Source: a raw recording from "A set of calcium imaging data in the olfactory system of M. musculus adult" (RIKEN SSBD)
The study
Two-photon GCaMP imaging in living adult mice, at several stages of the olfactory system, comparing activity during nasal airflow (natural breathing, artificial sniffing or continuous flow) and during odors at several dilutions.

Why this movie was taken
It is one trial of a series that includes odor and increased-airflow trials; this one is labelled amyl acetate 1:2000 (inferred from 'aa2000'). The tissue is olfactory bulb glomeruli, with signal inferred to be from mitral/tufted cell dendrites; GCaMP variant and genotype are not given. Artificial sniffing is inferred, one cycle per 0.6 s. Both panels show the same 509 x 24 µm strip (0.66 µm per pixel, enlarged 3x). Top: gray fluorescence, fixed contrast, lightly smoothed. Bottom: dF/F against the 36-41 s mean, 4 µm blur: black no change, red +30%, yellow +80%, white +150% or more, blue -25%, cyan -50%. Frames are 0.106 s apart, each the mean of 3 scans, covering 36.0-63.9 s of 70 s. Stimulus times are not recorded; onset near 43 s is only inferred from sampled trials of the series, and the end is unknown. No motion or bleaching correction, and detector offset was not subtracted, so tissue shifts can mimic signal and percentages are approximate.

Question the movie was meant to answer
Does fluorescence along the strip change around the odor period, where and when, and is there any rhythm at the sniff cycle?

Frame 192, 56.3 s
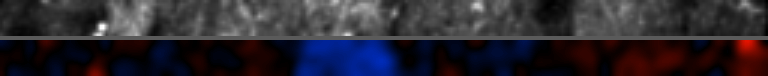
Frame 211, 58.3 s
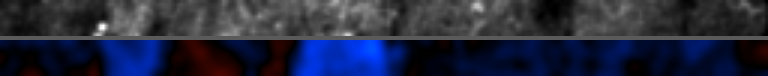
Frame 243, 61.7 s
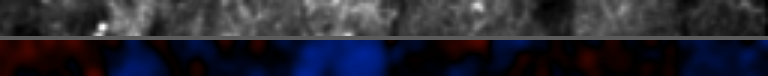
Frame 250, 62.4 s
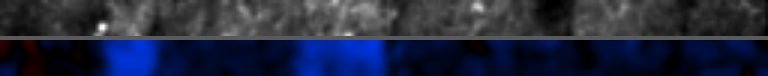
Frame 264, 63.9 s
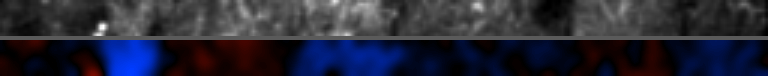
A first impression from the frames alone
Seconds-long low with a sharp border that begins as odor drive ends. Seen: this glomerulus averages about 5% above reference late in the odor period. It drops to 13-15% below by 56.3 s and about 16% below for several sniffs, then recovers only to about 13% below by 61.7 s. The edge follows the glomerular border, neighbours are largely spared, and the 0.6 s swing continues on the low. Inference: the phasic sniff input survives while a tonic component is lost, so tonic and phasic drive look separable. The drop begins after the response had already decayed, so it appears tied to offset rather than to fading excitation. By the earlier comparison, a similar low followed airflow without odor, so it may follow stimulus history rather than odor identity. Candidate causes are sensory-neuron after-suppression, lasting periglomerular or short-axon inhibition, or slow potassium currents.

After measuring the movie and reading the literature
One glomerulus stays dim after odor or airflow
In one mouse's olfactory bulb, one glomerulus (a small cluster of nerve endings serving one smell receptor type) stayed below its resting brightness for the last eight seconds of both recordings examined, one with an odor and one with increased nasal airflow; in the airflow recording it was already low before the stimulus seemed to end.

Missing evidence first: no unstimulated trial was available, stimulus times are inferred, and neither input nor focus was recorded. Cause is therefore untested, and the claims below cover one glomerulus in two trials.

Each glomerulus pools input from sensory neurons of one receptor type, so a signal that stops at its border suggests a process private to one channel. The reported low is real. In the odor trial the second bright glomerulus sits 2-5% above reference late in the stimulus, breaks at 55.45 s, reaches about -16% on the displayed scale and is still about -12% at 62-64 s. From 56.4 s, 13 of 13 sniff cycles lie below every pre-stimulus cycle. The same is true of 13 of 13 in the increased-airflow trial. Among eight regions measured, only this one is strongly low throughout in both trials. Smaller or less consistent lows appear elsewhere: the first bright glomerulus after odor (it also wandered beforehand), the strongest responder after odor, and two others briefly after airflow. The overall post-stimulus profiles correlate only 0.65. Lateral shift is small, but focus and blood volume are not excluded.

The airflow trial changes the reading. There the glomerulus is below its pre-stimulus range in 12 of 12 cycles from 48.0 to 54.6 s, and the later fall is slow, without a sharp break at the end. The two trials differ by about 10% before offset and by -2 to +3% after 56 s. The simplest account is suppression that accumulates during stimulation and is hidden by odor excitation. Build-up under odor itself is inferred, not seen.

The claim that tonic drive is lost while phasic input survives is not supported. Sniff-locked amplitude falls to 0.73 after odor and 0.67 after airflow, at least as much as the mean (0.80, 0.78). Tonic and phasic drive are not shown to be separable.

A linear adapting filter fitted to the stimulus period recovers too early. With a floor added and fitted to the whole trace, it comes within about 3-4.5 points of the low, though with different time constants in the two trials. Ordinary adaptation with a floor is therefore not excluded. Dendritic imaging cannot tell adapted sensory input from lasting local inhibition.

The nearest work opened, PMC8474650, reports rare suppressed and off-plus-suppression glomeruli in bulb output; PMC4585128 reports slow habituation. What remains new is a similar lasting low after odor and odorless airflow in one glomerulus. The likely source paper, Iwata and colleagues 2017, could not be read and may show it. Averaging and blur soften the border but cannot create the low; the excerpt hides its recovery. Blanks, varied durations, longer recordings and input imaging would decide.

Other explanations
No site or mechanism was tested; these are judgements.
1. Adaptation or after-suppression of the sensory neurons feeding G2 (about 40%). For: one glomerulus; after air as well as odor; mean and sniff amplitude fall together; PMC4585128 attributes habituation to reduced peripheral input. Against: no input imaging; PMC8474650 shows the bulb itself contributes adaptation.
2. Local inhibition by periglomerular, short-axon or other cells (about 32%). For: PMC8578712 finds mitral/tufted suppression that survives GABA-B block and is removed by APV+NBQX. Against: must outlast the drive by 8 s.
3. Slow potassium currents or calcium handling in the dendrites (about 13%). For: slow recovery. Against: the low is no deeper after the larger G2 excitation. That G5 (+170%) undershoots less is weak evidence, because glomeruli differ in resting level.
4. Focus, tissue or blood-volume change (about 10%). For: G2 pixels scale by nearly one factor; slow x drift in the airflow trial; G5, the dark gap and others also dip. Against: border, steady adjacent tissue, small lateral shift, recurrence. Z motion and local hemodynamics are not excluded.
5. Spontaneous drift unrelated to the stimulus (about 5%). G1 wanders by this much. Against: G2 cycle means were steady for 7 s in both trials and fell in both. Needs blanks.
6. Bleaching or a high reference period: unlikely; pre-stimulus slopes -0.17 and -0.04 %/s and similar starting brightness.

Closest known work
PMC8474650 (passages opened), the nearest: mitral/tufted glomerular calcium imaging. 438/500 measurements respond quickly and return to baseline; 62/500 are complex, including 2/500 with an off increase followed by suppression, 9/500 suppressed by odor and 18/500 switching to suppression on repeated odor. Same: glomerulus-specific suppression in output, and a sign change with repeated stimulation. Differs: no low shared by odor and odorless airflow in the passages read.
PMC4585128 (passages opened): 30 s odor reduces later responses for minutes, attributed to reduced peripheral input. Differs: tests later pulses; no lowered resting level in the passages read.
PMC8578712 and PMC6597857, passages opened: suppressed mitral/tufted calcium signals, including to clean-air inhalation. Differ: during stimulus or inhalation.
PMC13116878, passages opened: resting glomerular activity is glomerulus-specific and partly airflow-driven. Differs: no aftermath.
PMC6397952, passages opened: history-dependent firing decreases to concentration decrements, at sniff scale.
PMC3578271, passages opened: OFF and inhibited juxtaglomerular neurons.
PMC4219419, passages opened: slow mitral dynamics and occasional off-responses in long odor.
PMC3027679, passages opened: flow rate alters bulbar patterns.
Left as new: only the observation, in one glomerulus, of a similar lasting low after odor and after airflow.

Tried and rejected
Rejected as causes: lateral motion, repeated or saturated frames, bleaching. Rejected: phasic signal fully spared; a linear filter fitted to the stimulus period. Not rejected: adaptation with a floor, z focus, blood volume. The two-adaptation fit was degenerate and is unused. Control periods of 0.45-0.8 s give amplitudes 0.2-1.2 against 3.6-4.1 at 0.6 s, so the residual rhythm is real.
Limits of the data: frames average 3 scans and the display is blurred by about 4 um, so the true border could be sharper or softer and single dendrites are merged. Smoothing cannot create a seconds-long low. The 36-63.9 s excerpt hides full recovery and anything before 36 s. Display clipping inflates gray percentages but not sign or timing. Search limit reached; PMC11753174 not open.

